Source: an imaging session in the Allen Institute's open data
# Somatostatin cells in visual cortex: gaze reshapes the response, running scales it

A mouse watches the same photograph flash again and again. Three neighbouring inhibitory neurons in its primary visual cortex barely respond. Then the eye jumps sideways, and all three answer every flash with a large burst of activity. Eleven seconds later the eye moves part of the way back and the bursts stop. The picture has not changed, and the bursts stay away when the mouse, after a brief pause, runs on as fast as before.

Somatostatin (Sst) interneurons are often described as cells that average the activity of a wide patch of cortex and return a general inhibition. Most of the eleven Sst cells recorded here were nonetheless particular about what they saw. Their responses depended on where the eye was pointing, in several cells so strongly that one preferred picture was exchanged for another. Running scaled these responses but did almost nothing on a blank screen. A film drove ten of the cells far harder than any picture in the task, while the eleventh fell quiet in the film and grew active when a picture was left out.

## The circuit and the experiment

Other work has established the basic wiring. Sst cells collect excitation from many nearby pyramidal neurons, through synapses that strengthen during sustained firing, and they inhibit mainly pyramidal dendrites. They and a second class of interneuron, the VIP cells, inhibit each other. In visual cortex Sst cells favour high contrast and VIP cells low contrast (Millman and colleagues, 2020, eLife). The wide reach of their inputs has made Sst cells the usual candidates for suppressing responses to large stimuli.

This session comes from one male mouse, nearly six months old, whose Sst cells expressed the calcium indicator GCaMP6f. A single plane 290 micrometres deep in primary visual cortex, probably near the border of layers 2/3 and 4, was imaged 31 times a second. For an hour, one of eight natural pictures flashed for 250 milliseconds every 750 milliseconds, and the mouse earned water by licking when the picture changed. A few flashes were left out. Five minutes of grey screen came before and after the task, and ten repeats of a 30-second film ended the session.

The pictures were very familiar, having been seen in 29 earlier sessions. Performance was nevertheless modest. The mouse caught 95 of 189 changes, licked on 8 of 28 sham changes, and often licked too early. It ran during about 70% of flashes, typically near 40 centimetres per second. Its eye jumped sideways almost 600 times in the hour, with a median interval of three seconds.

A response below means the rise in fluorescence after a flash, as a percentage of resting fluorescence, which includes a large background and so understates the responses of dim cells. Ranges in brackets are 95% confidence intervals. All eleven cells responded to the pictures, two of them only weakly. Ten behaved broadly alike, reaching half their peak 90 to 160 milliseconds after picture onset. I call the eleventh the outlier.

## Eye position changes which picture a cell prefers

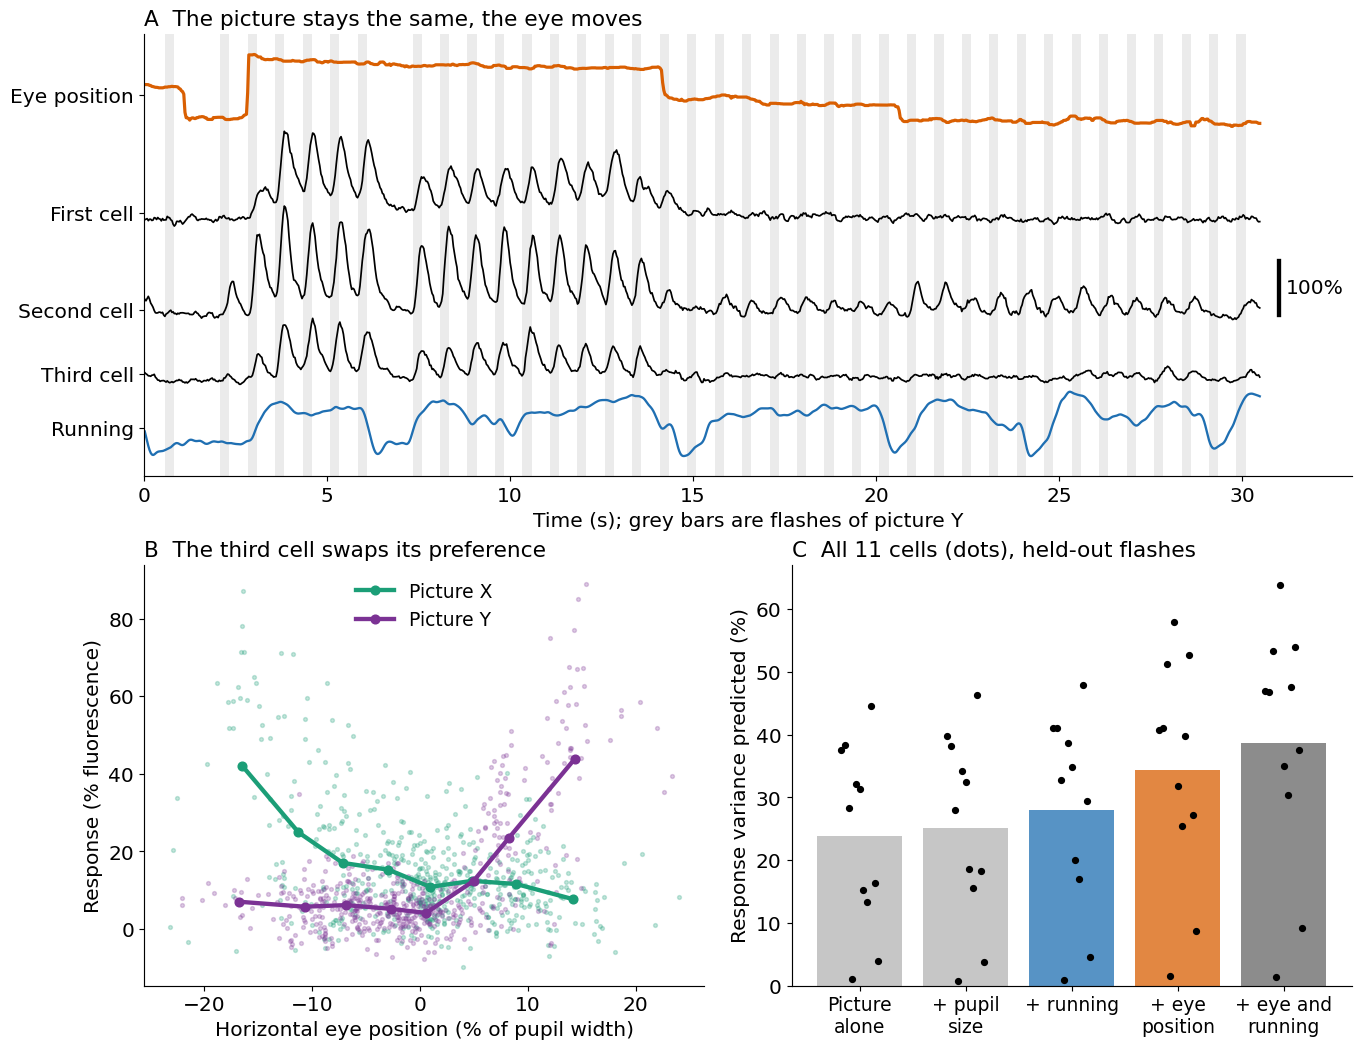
Panel A shows the episode described at the start, chosen for its clarity. The mouse also sped up at the first jump, but equally fast running later in the episode did not restore the bursts. Across the whole hour, the first cell responded to that picture by 1% when the eye lay in the outer fifth of its positions on one side, and by 53% in the outer fifth on the other side. The second cell went from 14% to 85%. Nine tenths of all eye positions fell within a span of about 30% of the pupil's width. Gaze was not calibrated, but the size of the eye suggests that this is roughly ten degrees or more.

Neither direction of gaze was simply better. The third cell, in panel B, responded to picture X by 31% and to picture Y by 6% with the eye to one side. With the eye to the other side, the responses were 10% and 34%. The reversal held when only running periods were considered.

Each of these three cells ranked the eight pictures consistently at a given gaze, with correlations of 0.94 to 0.98 between separate sets of flashes. Between the two extremes of gaze, the correlations fell to between −0.16 and 0.27. Such sensitivity was not universal. Three other cells kept nearly the same preferences wherever the eye pointed, with correlations of 0.80 to 0.88.

Across all eleven cells, the identity of the picture predicted 24% of the variance in responses to held-out flashes (panel C). Adding pupil size raised this to 25%, adding running to 28%, and adding eye position to 34%. Eye position and running together reached 39%. In the three most sensitive cells, eye position doubled the prediction, from 25% to 50%. In ten of the eleven cells, the true eye position predicted better than every time-shifted copy of it, although in one of them the gain was negligible.

Simpler explanations fall short. Letting gaze turn a cell's responses to all pictures up or down together reached only 26%, so the effect is specific to the picture. Gaze still added 11 percentage points after running, pupil size, elapsed time and sideways brain movement were taken into account. It still mattered more than three seconds after the last eye movement. On the grey screen, it altered the fluorescence of the ten similar cells by about 2% at most.

The consequence is that the population's signature for a picture is tied to gaze. From a single flash, the eleven cells identified which of the eight pictures was shown 59% to 71% of the time when the readout was learned and tested with the eye on the same side. Learned on one side and tested on the other, it scored 34% to 40%. Chance is 12.5%.

The probable mechanism is ordinary optics. An eye movement slides a different piece of the photograph onto the region of visual space that feeds the cell. This is compatible with pooling over many pyramidal neurons, since even a wide patch of cortex sees only part of the scene. Other work has found that the stimulus size an Sst cell prefers depends on how well the stimulus is centred on its receptive field (Dipoppa and colleagues, 2018, Neuron). Receptive fields were not mapped here, so their size and the responsible picture features remain unknown.

## Running multiplies visual responses

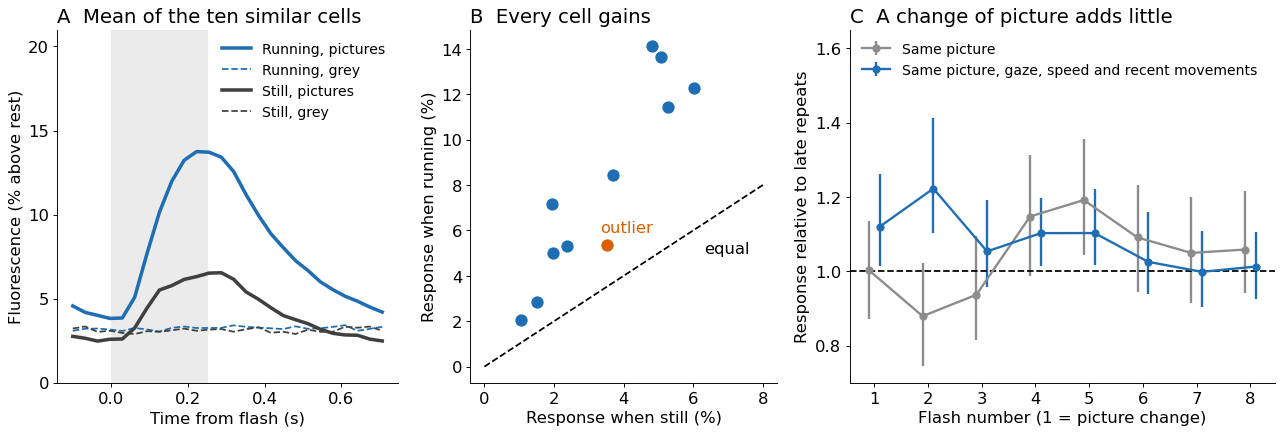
With picture and gaze held equal, the ten similar cells responded by 8.2% during running and 3.5% at rest, a factor of 2.35 (2.1 to 2.7). Every cell gained (panel B). The factors ranged from 1.9 to 3.7 among the ten, and the outlier gained least, at 1.5. The factor was 2.8 away from licking, so drinking does not account for it. It was 2.2 at matched pupil size, although the measured pupil also varied with gaze and is an imperfect gauge of arousal. Running also made the cells more informative: they identified the picture on 64% of running flashes and 42% of stationary ones.

Without a picture, running did almost nothing (panel A, dashed lines). The mouse ran just as fast in front of the grey screen, yet the mean fluorescence of the ten cells rose by only 0.2%. Single cells shifted by up to 2% in either direction, little enough to be tissue movement. Six of the ten produced no detectable calcium event in over nine minutes of grey.

A well-known model has running excite VIP cells, which then silence Sst cells. That cannot be the net effect here. Other studies also find that running enhances Sst activity during visual stimulation but not in darkness (Pakan and colleagues, 2016, eLife; Dipoppa and colleagues, 2018). The latter study found an increase on a grey screen too, which these cells largely lacked, though sparse firing could have escaped detection. A plausible account is that running strengthens the visual responses of the excitatory neurons that feed them, and Sst cells inherit that gain and sharpen it through their firing threshold.

## A change of picture adds little, and responses do not wear out

The change of picture is the event that earns water, but the ten cells gave it little emphasis. At matched picture, gaze and speed, their response to the first flash of a new picture was 1.12 times (1.00 to 1.25) their response to late repeats, meaning the ninth flash onward. A measure that counts only large calcium events gave a higher ratio, about 1.6. The glow of the surrounding tissue also favoured the change by 1.6, and subtracting all of it left the cells at 1.02 (0.89 to 1.17), so even their small average excess may be borrowed.

The cells also differed. Two of the ten preferred the first flash by a factor of 1.6 to 1.8, whereas one responded a quarter less. Responses on detected and missed changes did not differ reliably, with a ratio of 1.12 (0.88 to 1.38).

In the seconds after a change, responses dipped and then swelled at the fourth and fifth flashes (panel C above, grey). This swing largely followed the animal's movements. After a rewarded change the mouse stopped to drink, slowing to 3 centimetres per second by the second flash, and was back at 31 by the fifth. Eye movements were twice as common as usual when it set off again. Even among late repeats, responses were 34% larger within a second and a half of an eye movement, and about 20% larger when a run had just begun. The fourth and fifth flashes exceeded late repeats by about 30% after rewarded changes, but by only about 10% or less after missed ones.

With gaze, speed and recent movements held equal, no delayed peak remained (panel C, blue). The first two flashes exceeded late repeats by 17% (7% to 31%), the third to fifth by 9% (1% to 19%), and the excess was gone by the seventh. One guess is that any fresh image on the retina, whether from a new picture or a new gaze, recruits a little extra excitation that then adapts. A passing rise in arousal would also fit.

Thereafter, responses held steady. Flashes beyond the twenty-fifth repeat evoked 0.96 times (0.90 to 1.05) the response to the ninth through sixteenth. Over the hour the cells did appear to tire, responding 20% less in the last twenty minutes than in the first twenty. But running had fallen from 79% to 46% of flashes between those periods. At matched speed and gaze the ratio of late to early responses was 1.07 (0.96 to 1.17). The decline belonged to the animal's behaviour, and the cells remained as responsive as before.

## The cells fluctuate together when they are driven

Despite their individual preferences, the ten cells shared a broad ranking of the pictures, with a mean correlation of 0.55 between pairs. Their average response was 15% to the most effective picture and 1% to the least effective, which was the weakest picture for seven of them. Familiar pictures in the same task therefore probably call up very different amounts of dendritic inhibition at this spot in the cortex.

The cells also varied together from one flash of a picture to the next, with a mean pairwise correlation of 0.20. The three gaze-sensitive cells of the first figure, lying 66 to 110 micrometres apart, were tightly linked, at 0.46 to 0.57. Across all pairs, however, distance did not reliably predict coupling.

Gaze and running explained only a minority of this sharing. With both removed, the mean correlation was still 0.16, and the trio stayed near 0.4. This remaining correlation followed visual drive: it was 0.27 for the most effective picture and 0.05 for the least, and on the grey screen the correlation was 0.03. Some of this trend is expected because measurement noise dominates weak signals. A much stricter removal of the glow from surrounding tissue left a mean of 0.12, against zero for time-shifted activity. Common input from overlapping groups of pyramidal neurons is the probable source, although the electrical coupling known to exist between Sst cells could contribute.

## A film reveals how much range the task leaves unused

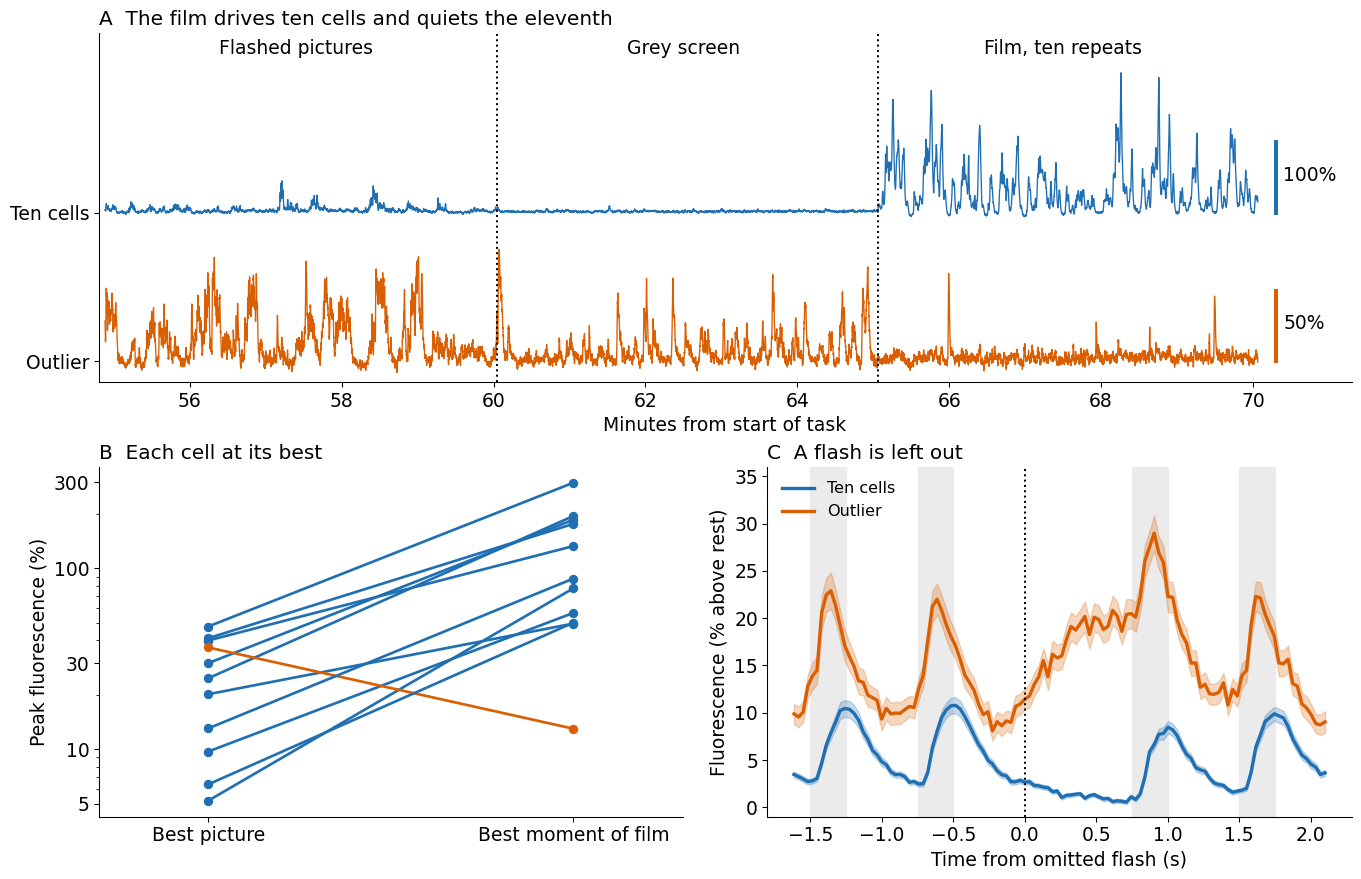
When the film began, the ten cells became far more active than they had been during the task (panel A). Each cell's average peak at its best moment of the film exceeded its average peak for its best picture, by a median factor of 6.2 and a range of 2.5 to 15 (panel B). The strongest cell reached almost 300%. The two cells that barely answered the pictures reached 50% and 78%, so they were capable of far more than the task drew from them.

The comparison favours the film, which offers more scenes to choose from and lets calcium accumulate without blank gaps. Against each cell's best picture seen at its best gaze during running, the film still won in all ten, but by a median factor of only 2.5. The level each cell reached in its most active 1% of time was 2.4 to 5.3 times higher in the film than in the task. The activity was locked to the film's content, with correlations of 0.52 to 0.76 between repeats, where time-shifted repeats stayed below 0.17.

Running cannot explain the difference, because the mouse averaged 14 centimetres per second during the film and 26 during the task. The pupil was about 15% wider, however, so arousal may have contributed. Running kept its usual influence and roughly doubled film responses. There was no steady habituation: mean activity was 42% on the first showing, 43% on the eighth and about a fifth lower on the last. It fell to 11% on the sixth, when the mouse mostly stopped and licked.

Sustained, moving input should suit synapses that strengthen with use, whereas a quarter-second flash may end before they reach full strength. This is my preferred explanation. The film also differed in familiarity and in requiring no decision, and one session cannot separate these factors.

## One cell climbs through the gaps and falls quiet in the film

When a flash was omitted, the ten cells simply continued to decay toward rest, and their response to the next flash was no larger than usual. The outlier climbed through the gap by 9% (7% to 11%), rising on three quarters of the 178 omissions (panel C above). It did so when the mouse stood still, and when there was neither a lick nor an eye movement. The surrounding tissue showed a smaller rise, but subtracting all of it still left 7%.

The cell differed in other ways too. Its picture response peaked at about 130 milliseconds, against 190 to 290 for the rest. It responded 1.6 times as strongly to a changed picture as to late repeats. Its flash-to-flash fluctuations were almost independent of the others, with a correlation of 0.04. On the final grey screen it sat at 11% above rest during running and 2% during stillness, and on the first the difference was about half as large. During the film it stayed near 3% whether or not the mouse ran, apart from a few brief bursts.

The rise during omissions need not be a signal of surprise. With several pictures it was already under way in the ordinary blank, before any flash was overdue. Its size depended on the picture being repeated, ranging from nothing to 18%. A slow rebound from picture-evoked inhibition, normally cut short by the next flash, would produce this pattern.

Ramping between familiar pictures and through omissions is known from VIP cells in this task (Garrett and colleagues, 2020, eLife), as is activation by running in other settings. My guess is that the outlier, like a VIP cell, is inhibited by ordinary Sst cells, which would explain its silence during the film. Against a simple seesaw, its best picture was also among the most effective for the others, and their fluctuations were not opposed. Its identity is uncertain. It could be an unusual Sst subtype, but this mouse line also labels a small share of fast-spiking interneurons (Hu and colleagues, 2013, Frontiers in Neural Circuits).

## What this suggests about Sst inhibition

These are eleven cells in one plane of one mouse, so the proportions are not population estimates. Calcium reports firing indirectly and may exaggerate ratios, and neither the inputs nor the targets of the cells were recorded.

Within those limits, most of the cells behaved as if they followed the visual drive from a limited part of the retina, scaled by locomotion and only modestly affected by the task's decisive event. If their output follows their calcium, the inhibition reaching pyramidal dendrites is redistributed every few seconds as the eye moves, even while the scene stays the same.

